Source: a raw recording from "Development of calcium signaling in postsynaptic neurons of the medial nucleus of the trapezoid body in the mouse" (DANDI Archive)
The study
The medial nucleus of the trapezoid body (MNTB) is an auditory brainstem relay of glycinergic neurons, each driven by a giant glutamatergic synapse, the calyx of Held. The authors image calcium in slices from mice aged one day to three weeks, spanning hearing onset (about day 12), during transmitter receptor agonists or trains of electrical stimuli.

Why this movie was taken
It is one of many recordings made to compare receptor-driven calcium signals across ages; nobody chose it for what it shows. AMPA, an agonist of AMPA-type glutamate receptors, was applied to a slice from a female at postnatal day 14. Application times and doses are not stored. Widefield GCaMP fluorescence brightens as calcium rises. Left: fluorescence at one fixed contrast, not bleaching-corrected. Right: change from the first 40 s, roughly bleaching-corrected (black -7.3%, dark grey none, white +22%), without background subtraction. The clip runs 0 to 594.9 s in 199 frames, about 3 s apart; pixels are binned 3x3. Scale is not recorded. Motion is uncorrected: on the right, paired light and dark edges suggest tissue movement, slowly darkening cells may be bleaching, and bands or uniform shifts may be optical. The picture may be rotated or mirrored.

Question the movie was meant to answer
Does calcium in MNTB cells change during the AMPA recording at this age, and if so when, where and by how much?

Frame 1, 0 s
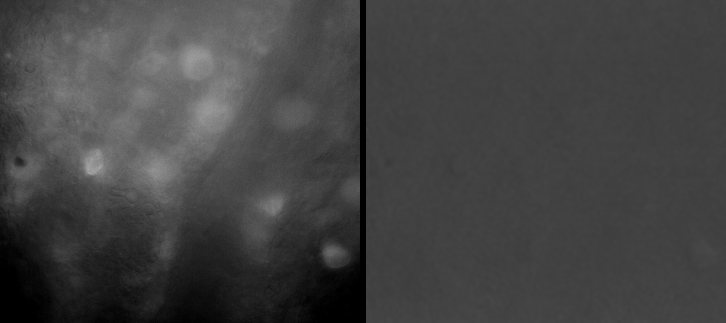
MNTB principal neurons lie at rest in this slice. Each is a compact glycinergic cell that normally receives one calyx of Held on its soma, whose glutamate opens AMPA receptors and drives a spike for nearly every presynaptic spike. That inhibitory output helps brainstem circuits compare sound between the ears. At P14, just past hearing onset, AMPA receptors in this nucleus are known to be shifting toward fast subunits, and maturing neurons gain potassium conductances that limit depolarization. Bath AMPA bypasses the calyx and tests what the receptors can still do: calcium could enter through calcium-permeable AMPA receptors, or through voltage-gated channels once the membrane depolarizes. Desensitization, buffering and extrusion would restrain the rise.

About ten rounded GCaMP-containing cell bodies are visible, a few crisp and the rest blurred because they probably lie deeper, amid a haze of out-of-focus cells and neuropil. The dimmer diagonal band may be a fibre tract. Resting brightness varies between cells, but it mixes expression, depth and calcium, so the brightest few are not necessarily the most active; they could also be stressed. The change map is almost flat, as expected within the baseline window, so no cell shows a clear calcium transient yet.

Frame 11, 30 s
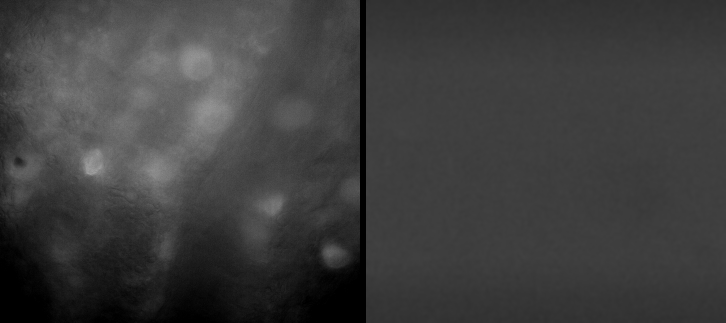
The MNTB neurons stay at rest through the first 30 s: no cell body, and no patch of the neuropil between them, brightens or dims beyond the flicker from one frame to the next. The faint shading along the edges of the change map comes and goes and crosses cells and background alike, so it is probably uneven illumination rather than calcium.

A steady GCaMP signal suggests that calcium entry and extrusion are balanced in these somata, with no spontaneous transients large enough to detect. Brief single-spike calcium signals could still be missed at one frame every 3 s, and out-of-focus haze dilutes small changes. The brightest cells are as flat as the dim ones, so their brightness does not reflect visibly fluctuating calcium, though a steadily raised level remains possible. Since this interval lies inside the baseline window, its flatness says nothing yet about AMPA sensitivity, but gives a quiet reference for any later rise.

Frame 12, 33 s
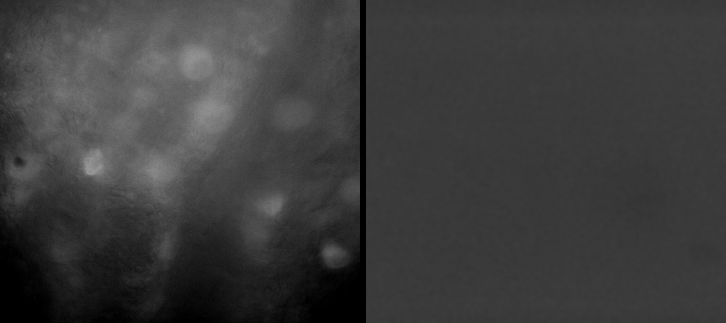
The MNTB neurons remain at rest between 30 and 33 s, with no calcium change in any soma or in the neuropil. The change map darkens very slightly, but it does so evenly across cells, the spaces between them and the presumed fibre tract. Calcium leaving the cytoplasm should follow the outlines of GCaMP-containing cells, so this shift is more likely a small fluctuation in illumination.

The sharply focused somata and the blurred ones keep the same brightness relative to their surroundings, which suggests that pumps and exchangers are still matching whatever calcium leaks in. This is still within the baseline window, so it cannot show whether AMPA has reached the tissue. It does show that a uniform shift of this size can arise without cellular activity; a convincing response should stand out cell by cell, or as a larger and sustained rise.

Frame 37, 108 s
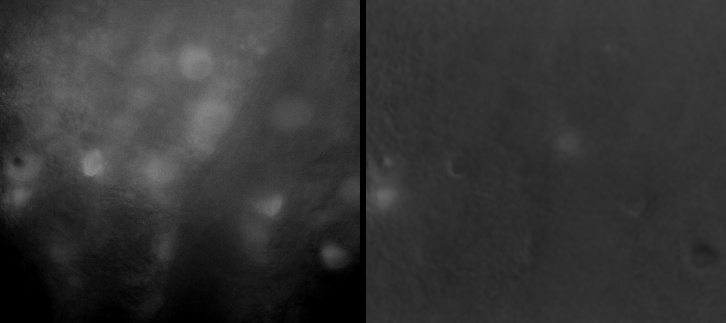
Calcium is now rising in two separate cells while most MNTB cells stay quiet. A dim cell beside the one with the dark centre is almost flat until 84-87 s, clearly brighter by 96 s, and by 105-108 s reads about 5 points above the general field. A second, blurred spot, probably a deeper soma, emerges more slowly from about 90 s and stands about 2 points above the field by 108 s. Haze dilutes both, so the true rises are probably larger.

These local increases, which build over several frames, could mark AMPA arriving: calcium may enter through AMPA receptors or voltage-gated channels faster than it is cleared. Without the application time, spontaneous activity or failing calcium control in a damaged cell remains possible, and either cell could be glial. The other somata may differ in agonist access, receptors or excitability.

The crescent on the crisp bright soma, and probably the dot in the dark-centred cell, began by 45 s and fit slow tissue drift; the darkening soma across the slice may be bleaching or moving.

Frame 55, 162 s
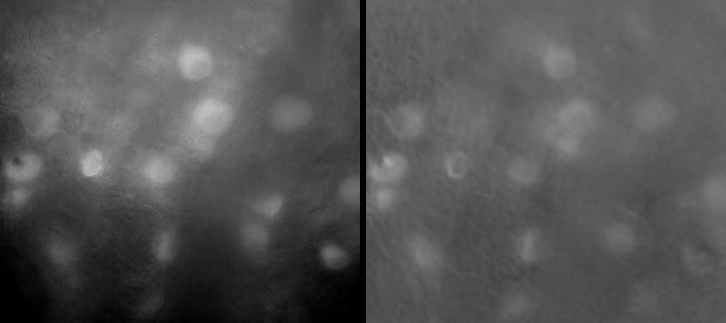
Calcium is now rising across much of the MNTB cell population, the first response that looks like bath AMPA reaching the tissue. Most somata stay flat through 135 s. A few begin to brighten at 141-144 s, many more are up by 153 s, and the soma between the crisp bright cell and the central pair follows at about 156 s. Many reach roughly 5-8% above baseline, before allowing for haze. The background also gains about 5-6 points, probably from out-of-focus cells and neuropil, though an optical shift could contribute.

The isolated bright soma across the slice is one of the first to respond. Between 138 and 147 s its whole profile brightens by about 3 points while the field gains less than 1, too sudden and too uniform across the cell for drift. Its lead over the field then shrinks as the rest of the slice catches up. The crisp bright soma begins a smaller cell-shaped rise at about 147 s.

Near-synchronous recruitment fits a shared agonist, with AMPA receptors depolarizing cells and calcium entering through them or voltage-gated channels. Staggered onsets could reflect depth or excitability. The crisp triangular soma does not rise above its surroundings while its blurred neighbour does, so resting brightness alone does not predict sensitivity.

The cell beside the dark-centred one had mostly faded by about 126-138 s before rising again with the population, suggesting a separate earlier transient. The deeper spot kept climbing to about 141-147 s, so it could be an early responder.

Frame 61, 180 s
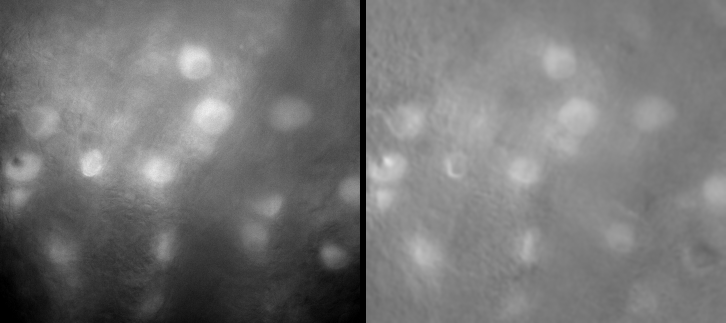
Calcium keeps climbing in much of the MNTB population, so the response looks like continuing agonist drive rather than a brief transient. Frame by frame, the late-starting soma between the crisp bright cell and the central pair pulls steadily further above its surroundings, as do the blurred soma below the dark-centred cell's group and the one at the field edge. Many somata now read about 12-14% above baseline, but the background has also climbed to about 8%, so only part is clearly their own.

The background could be rising through neuropil calcium and light from deeper cells, or through an optical change, since even the presumed fibre tract brightens. A uniform gain alone would not explain the unequal somata. The crisp bright soma now outshines its surroundings by about 30% more than before onset, so it is responding too. The isolated bright soma still brightens in raw fluorescence but more slowly than the field; its early lead has shrunk since 147-153 s, as if its own calcium were already being cleared, though bleaching or drift may contribute.

The small spot below the central pair loses contrast with its immediate neighbours as they light up. It still holds a lead of about 5 points over the general field, so its early rise has levelled off rather than decayed, with entry and extrusion probably near balance.

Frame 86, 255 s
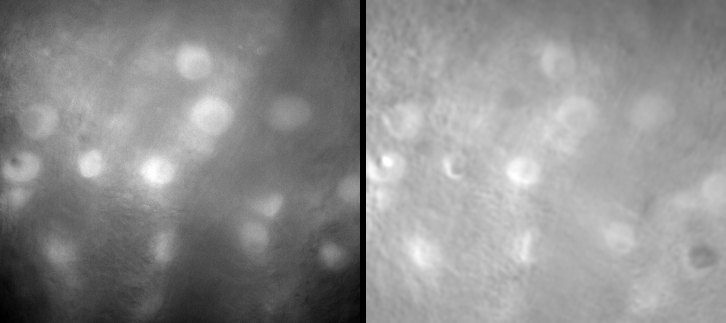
Calcium responses in the MNTB cells are now diverging: one soma climbs to a plateau while others begin to recover. The late-starting soma between the crisp bright cell and the central pair keeps rising, more slowly as it nears its peak, from about 14% above baseline at 180 s to 19% at 198 s and about 21% by 210 s. It stays near that level to about 243 s and is slightly lower, just under 20%, at 255 s. Continuing entry through AMPA receptors or voltage-gated channels probably nearly balances its extrusion.

The central pair and the field-edge soma instead lose contrast with their surroundings from about 200-210 s, and by 255 s have lost about half of it or more. Desensitization, reduced channel opening or faster clearance could explain this, as could drift or focus change, since the pair also look more ring-like.

The background climbs with these cells to about 12-13%, even in the presumed fibre tract. A one-frame dip at 192 s is shared by everything and is probably optical. Neuropil calcium may contribute to the climb, but only the excess over surroundings is secure. The isolated bright soma lags further: its raw fluorescence still rises to about 230 s, but its contrast has fallen back to its level before onset by about 225 s. That fits a brief early response giving way to clearance, with bleaching or drift added.

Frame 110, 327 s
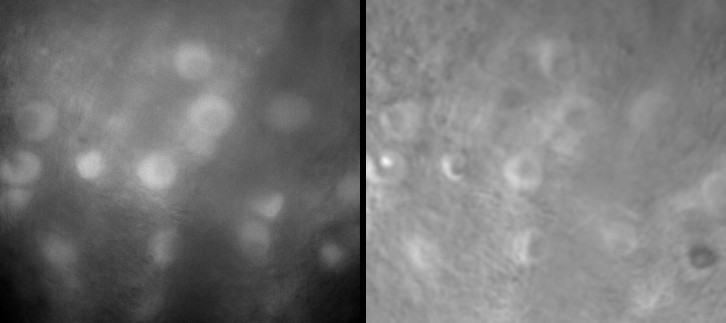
Calcium is now recovering across the responding MNTB cells, with extrusion and buffering outpacing entry. The late-starting soma between the crisp bright cell and the central pair leaves its plateau early in this interval and declines steadily, from nearly 20% above baseline at 255 s to about 19% at 267 s and 13% by 327 s. The blurred soma below the triangular cell and the early responder beside the dark-centred cell also fade. The slow, shared decline fits AMPA washing out, receptor desensitization or less voltage-gated entry; without application times these cannot be separated.

The background falls too, from about 12% to 9%, but the late soma's lead over it shrinks from roughly 7 to 3-4 points, so the recovery is not only optical.

That soma's centre fades more than its edge, leaving a ring, while its raw outline looks broader and flatter. Swelling from ion and water entry is possible, but defocus or drift is at least as likely: the crisp cell's crescent persists and the dark centre of its neighbour fades. The isolated soma, its own early rise over, drops further below its surroundings.

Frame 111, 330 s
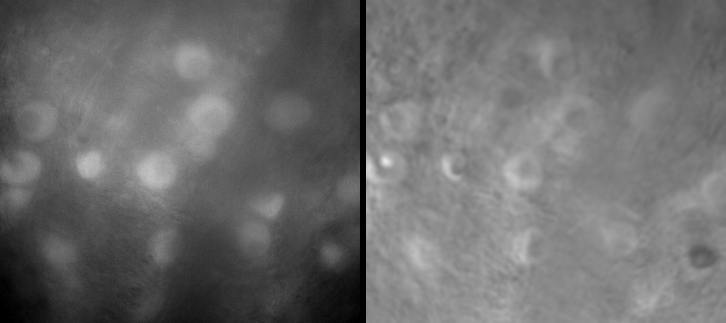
The MNTB cells show no new calcium event in these 3 s; they remain partway through recovery. The late-starting soma keeps its ring, with a brighter edge than centre, and nearly the same excess over its surroundings. Its extrusion is probably still slightly outpacing calcium entry, but too slowly for one frame interval to reveal. The other responding somata also hold their contrast, with no sign of a second wave of recruitment.

The change map darkens by roughly 1%, but it does so across somata, neuropil and the presumed fibre tract alike. That resembles the small uniform shift at 33 s, so it is more likely optical than a sudden step in calcium clearance, although shared recovery could contribute a little.

Many somata and the background still read above baseline. Residual AMPA or slow clearance could keep calcium raised, but drift and imperfect bleaching correction make the remaining amount uncertain.

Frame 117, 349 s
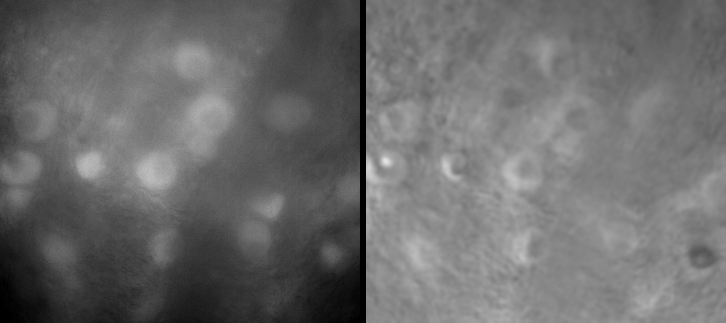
The MNTB cells continue their slow recovery, with no new calcium transient and no second wave of recruitment across these 19 s. The late-starting soma sheds a further half point or so of its lead over the field, a rate of about 2 points per minute, and the dark-centred cell, the one beside it and the blurred soma below them lose about 1 point per minute. Removal of calcium is therefore probably still ahead of entry, although the loss over 19 s is barely larger than the frame-to-frame flicker, and bleaching or drift could contribute.

The late-starting soma keeps its bright rim, with a centre close to the level of its surroundings. GCaMP's exclusion from the nucleus would not alone explain this ring, because the same centre was brighter than the rim at the peak. Calcium confined beneath the membrane should even out by diffusion well within this time, so a lasting rim fits a soma that has widened or defocused better than local calcium entry. Mild swelling after agonist-driven ion and water uptake is possible but unproven. The remaining rim brightness is thus a poor measure of calcium still raised.

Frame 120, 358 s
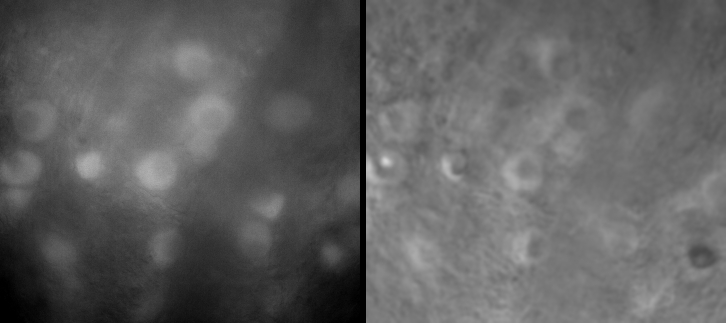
The MNTB cells show no new calcium event between 349 and 358 s. The late-starting soma keeps its raised rim and lower centre with almost the same excess over its surroundings, and the blurred responders near the dark-centred cell's group also hold their contrast. Any remaining extrusion of calcium is therefore too slow to resolve over 9 s, in keeping with a shallow tail of recovery rather than a renewed response to AMPA.

The whole change map darkens by about 1-2%, but it dips, partly rebounds and dips again, across somata, neuropil and presumed fibre tract together. Cells differing in depth and sensitivity are unlikely to clear and regain calcium in such step, so this is probably optical. It also means that the few percent left in the background cannot be read as calcium still raised in the neuropil; cell-to-surround differences remain the safer measure of recovery.

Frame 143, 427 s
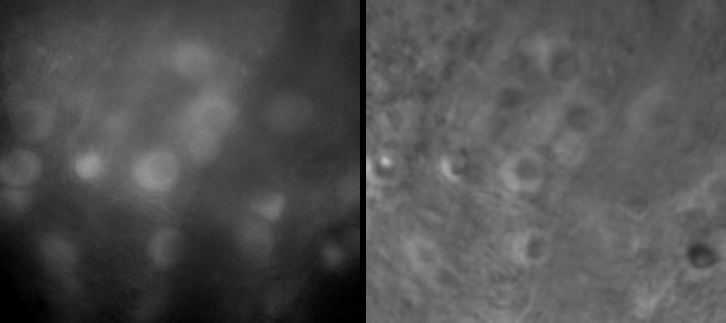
The MNTB cells continue a slow calcium recovery that is decelerating: the late-starting soma's lead over the field now shrinks by about 1 point per minute, roughly half the rate of the previous half minute. The blurred soma below the dark-centred cell's group loses much of its excess over its surroundings, gradually from about 370 s, and the one below the triangular cell nearly merges into the background. Extrusion and mitochondrial uptake are probably still slightly outpacing entry as AMPA drive wanes; no cell is newly recruited.

The whole field also falls by about 2%, from roughly 6% to 4% above baseline. Neuropil recovery may contribute, but bleaching or optical drift could too.

The late-starting soma keeps its rim, while its centre and those of the central pair sink below their surroundings. The deeper soma just below the central pair, probably the early responder that first rose near 90-108 s, stays slightly raised. In raw fluorescence, that cell and the soma beneath the late-starting one look rounder and fuller. Shape changes in several cells favour focal drift, perhaps with swelling, over calcium held at the membrane.

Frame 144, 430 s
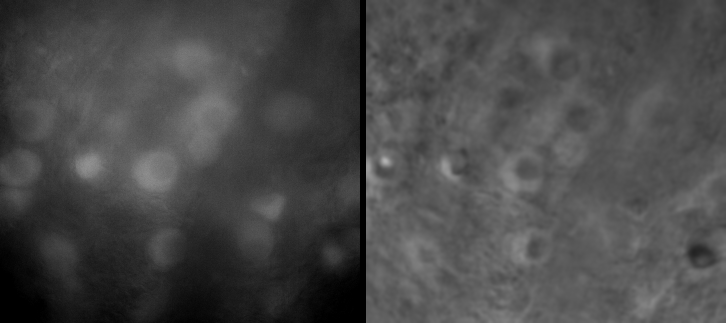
The MNTB cells show no new calcium event in these 3 s and remain in the shallow tail of recovery. The late-starting soma keeps its rim and sunken centre, and neither the central pair nor the blurred responders gain or lose contrast against their surroundings. Any calcium still being extruded or taken up by mitochondria is leaving too slowly to see in one frame interval, and no cell is newly recruited.

The change map darkens slightly, by about 1% or less, across somata, neuropil and the presumed fibre tract together. As with the earlier uniform dips, this is more likely optical than a sudden shared step in clearance. The crescent on the crisp bright soma and the dot in the dark-centred cell are also unchanged, which fits slow displacement of the tissue rather than ongoing calcium signals.

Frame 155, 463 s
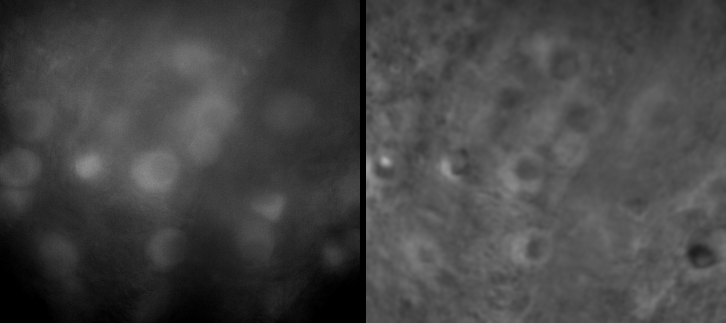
The MNTB cells stay in the flat tail of recovery from 430 to 463 s, with no new recruitment and no second rise. The late-starting soma keeps its rim and sunken centre, and the blurred responders near the triangular and dark-centred cells hold what little contrast they have left. Calcium entry and removal are therefore close to balance in these somata, and any further extrusion is too slow to separate from drift.

The deeper soma below the central pair, probably one of the two early responders, remains slightly raised across its whole profile rather than only at its rim, about 2 points above the field. That makes it a somewhat better candidate for residual cytosolic calcium, though a focus shift that makes it look fuller would do the same.

The field drifts down by about 1%, to roughly 2% above baseline, across cells, neuropil and the presumed fibre tract alike, so bleaching or an optical change is as likely as neuropil recovery. The isolated soma stays dark, with no second response.

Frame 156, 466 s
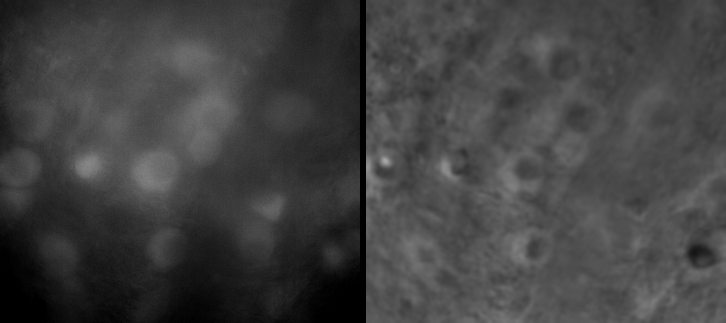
The MNTB cells show no new calcium event in these 3 s. The late-starting soma, the central pair and the blurred responders keep the same contrast against their surroundings, so entry and removal of calcium remain near balance, or too slow to separate over one frame. The slight darkening, about 1% or less, spans somata, neuropil and the presumed fibre tract together and is probably optical, like the earlier uniform dips.

The lasting rims are lopsided in a shared direction. The late-starting soma and the soma beneath it are both brightest on the side where the crisp bright cell carries its crescent, with darker areas toward the opposite side. Separate cells are unlikely to hold calcium against the same flank, so a common sideways tissue shift probably contributes to these rims, alongside the defocus or swelling suggested earlier. That further weakens the rims as evidence of residual AMPA-driven calcium.

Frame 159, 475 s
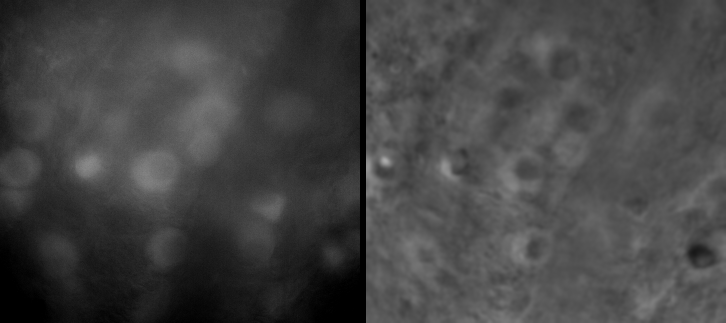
The MNTB cells show no new calcium event between 466 and 475 s. The late-starting soma keeps its lopsided rim and sunken centre, the deeper soma below the central pair stays slightly raised across its profile, and the faint remains of the blurred responders hold their contrast. Whole-field brightness varies by no more than about 1%, in somata, neuropil and the presumed fibre tract together, so it carries no cell-specific signal.

Several minutes after the peak, no responder shows a rebound or repeated slow transients. Calcium removal has probably brought these somata close to a steady level, with little AMPA drive left or with receptors desensitized, although brief single-spike signals would be missed at this frame rate. Whether that level is the original resting calcium cannot be settled, because the remaining differences are as small as those produced by drift and bleaching.

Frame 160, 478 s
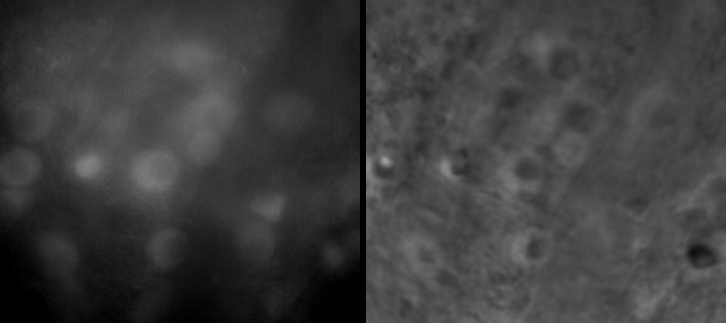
The MNTB cells show no new calcium event in these 3 s. The late-starting soma keeps its lopsided rim and sunken centre, the soma beneath it keeps the same pattern, and the deeper soma below the central pair stays faintly raised, so calcium entry and removal remain too closely matched to separate over one frame.

The change map darkens by roughly 1%, across somata, neuropil and the presumed fibre tract together. Cells that rose at different times and recovered at different rates are unlikely to lose calcium in a single shared step, so this is probably another optical fluctuation.

The crisp bright soma keeps a bright crescent on one flank and a dark one on the other, with its middle close to the surroundings. That pairing fits a displaced cell, and gives no sign that this neuron still holds AMPA-driven calcium, though a small residual rise could be hidden by bleaching.

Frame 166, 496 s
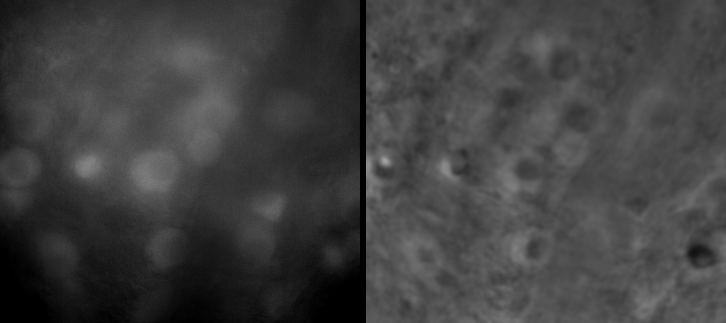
The MNTB cells show no new calcium event from 478 to 496 s, and no soma is newly recruited. The late-starting soma keeps its lopsided rim, the central pair keep their sunken centres, and the deeper soma below them stays faintly raised, so calcium entry and removal still appear close to balance. The field flickers by about 1% or less, in somata, neuropil and the presumed fibre tract together, which gives no evidence of a cellular response.

The large blurred soma lying apart in the dimmer region carries a faint arc along the flank facing the central pair, roughly the same side as the other lopsided rims. This adds to the case for a common tissue shift rather than locally held calcium. The deeper soma below the pair also has a slightly brighter border around a mottled interior, so it is only weak evidence of residual cytosolic calcium.

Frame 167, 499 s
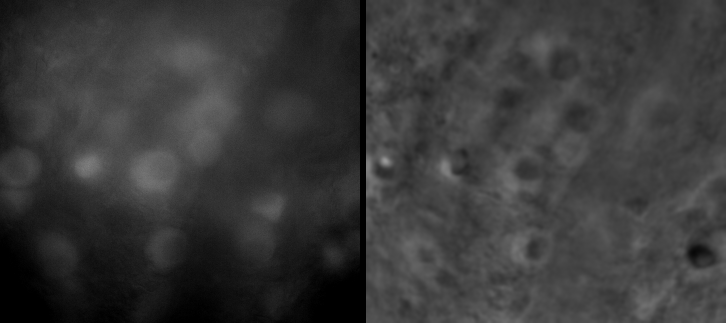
The MNTB cells show no new calcium event between 496 and 499 s, and no soma is newly recruited. The late-starting soma keeps its lopsided rim and sunken centre, and the deeper soma below the central pair stays faintly raised. Calcium entry and removal therefore still look balanced, or change too slowly to register in one frame. The change map darkens by roughly 1%, but in somata, neuropil and the presumed fibre tract together, so this is probably another optical fluctuation.

The centres of the late-starting soma and of the central pair still read below their surroundings. Calcium falling below rest after a strong load is conceivable if pumps and exchangers stay upregulated, but it should darken the whole cytoplasm, rim included. Displacement or defocus, with some bleaching, explains a dark centre inside a bright edge more simply, so these cells give no secure evidence of a calcium undershoot.

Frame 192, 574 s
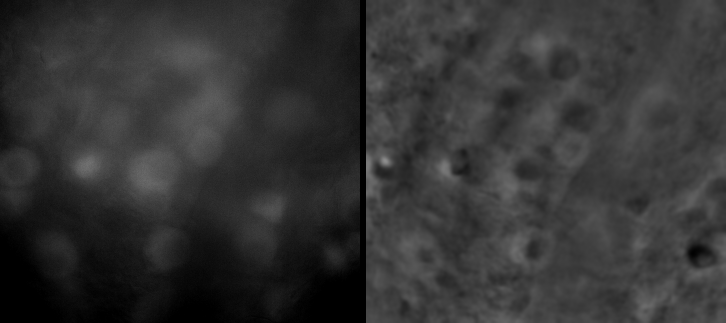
The MNTB cells show no new AMPA-like calcium response from 499 to 574 s; the last traces of the earlier one keep fading. The late-starting soma gradually loses much of its rim, leaving a dark centre that barely has a bright edge, while the soma beneath it keeps its lopsided rim and the deeper soma below the central pair its faint ring. Slow extrusion of residual calcium could contribute to the late soma's fading. However, its outline also softens in raw fluorescence, as do several neighbours, so drifting focus explains the loss at least as well.

The field slips by about 1% in somata, neuropil and presumed fibre tract, toward its baseline level, and the crisp bright cell's dark flank deepens slightly. The rough bleaching correction brings the field back to baseline at the end by design, so this level cannot by itself show recovery. Only the shrinking differences between cells and their surroundings speak for it, and they cannot show that every neuron has regained its original resting calcium.

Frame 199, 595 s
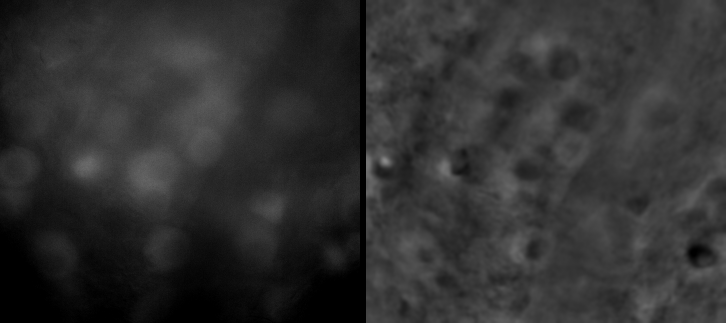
The MNTB cells show no new calcium event from 574 s to the end of the recording. The late-starting soma keeps its dark centre and almost no rim, and the soma beneath it, the central pair and the deeper soma below them hold their patterns. The field flickers by about 1% or less across cells and background alike. Calcium entry and removal appear near balance, without a late second response.

Over the whole movie, many somata brightened together from about 141-162 s, the isolated bright soma briefly and among the first. The strongest reached about 21% above baseline near 210-231 s, and the excess over surroundings then shrank over minutes. This one slow rise and recovery is consistent with P14 neurons still converting AMPA receptor activation into a calcium load they can clear. The entry route, and whether recovery reflects washout or desensitization, remain open. Because the background rose by about 13% at the peak, focus drifted, and the bleaching correction returns the field to baseline by design, each cell's own amplitude and its return to true rest remain uncertain.

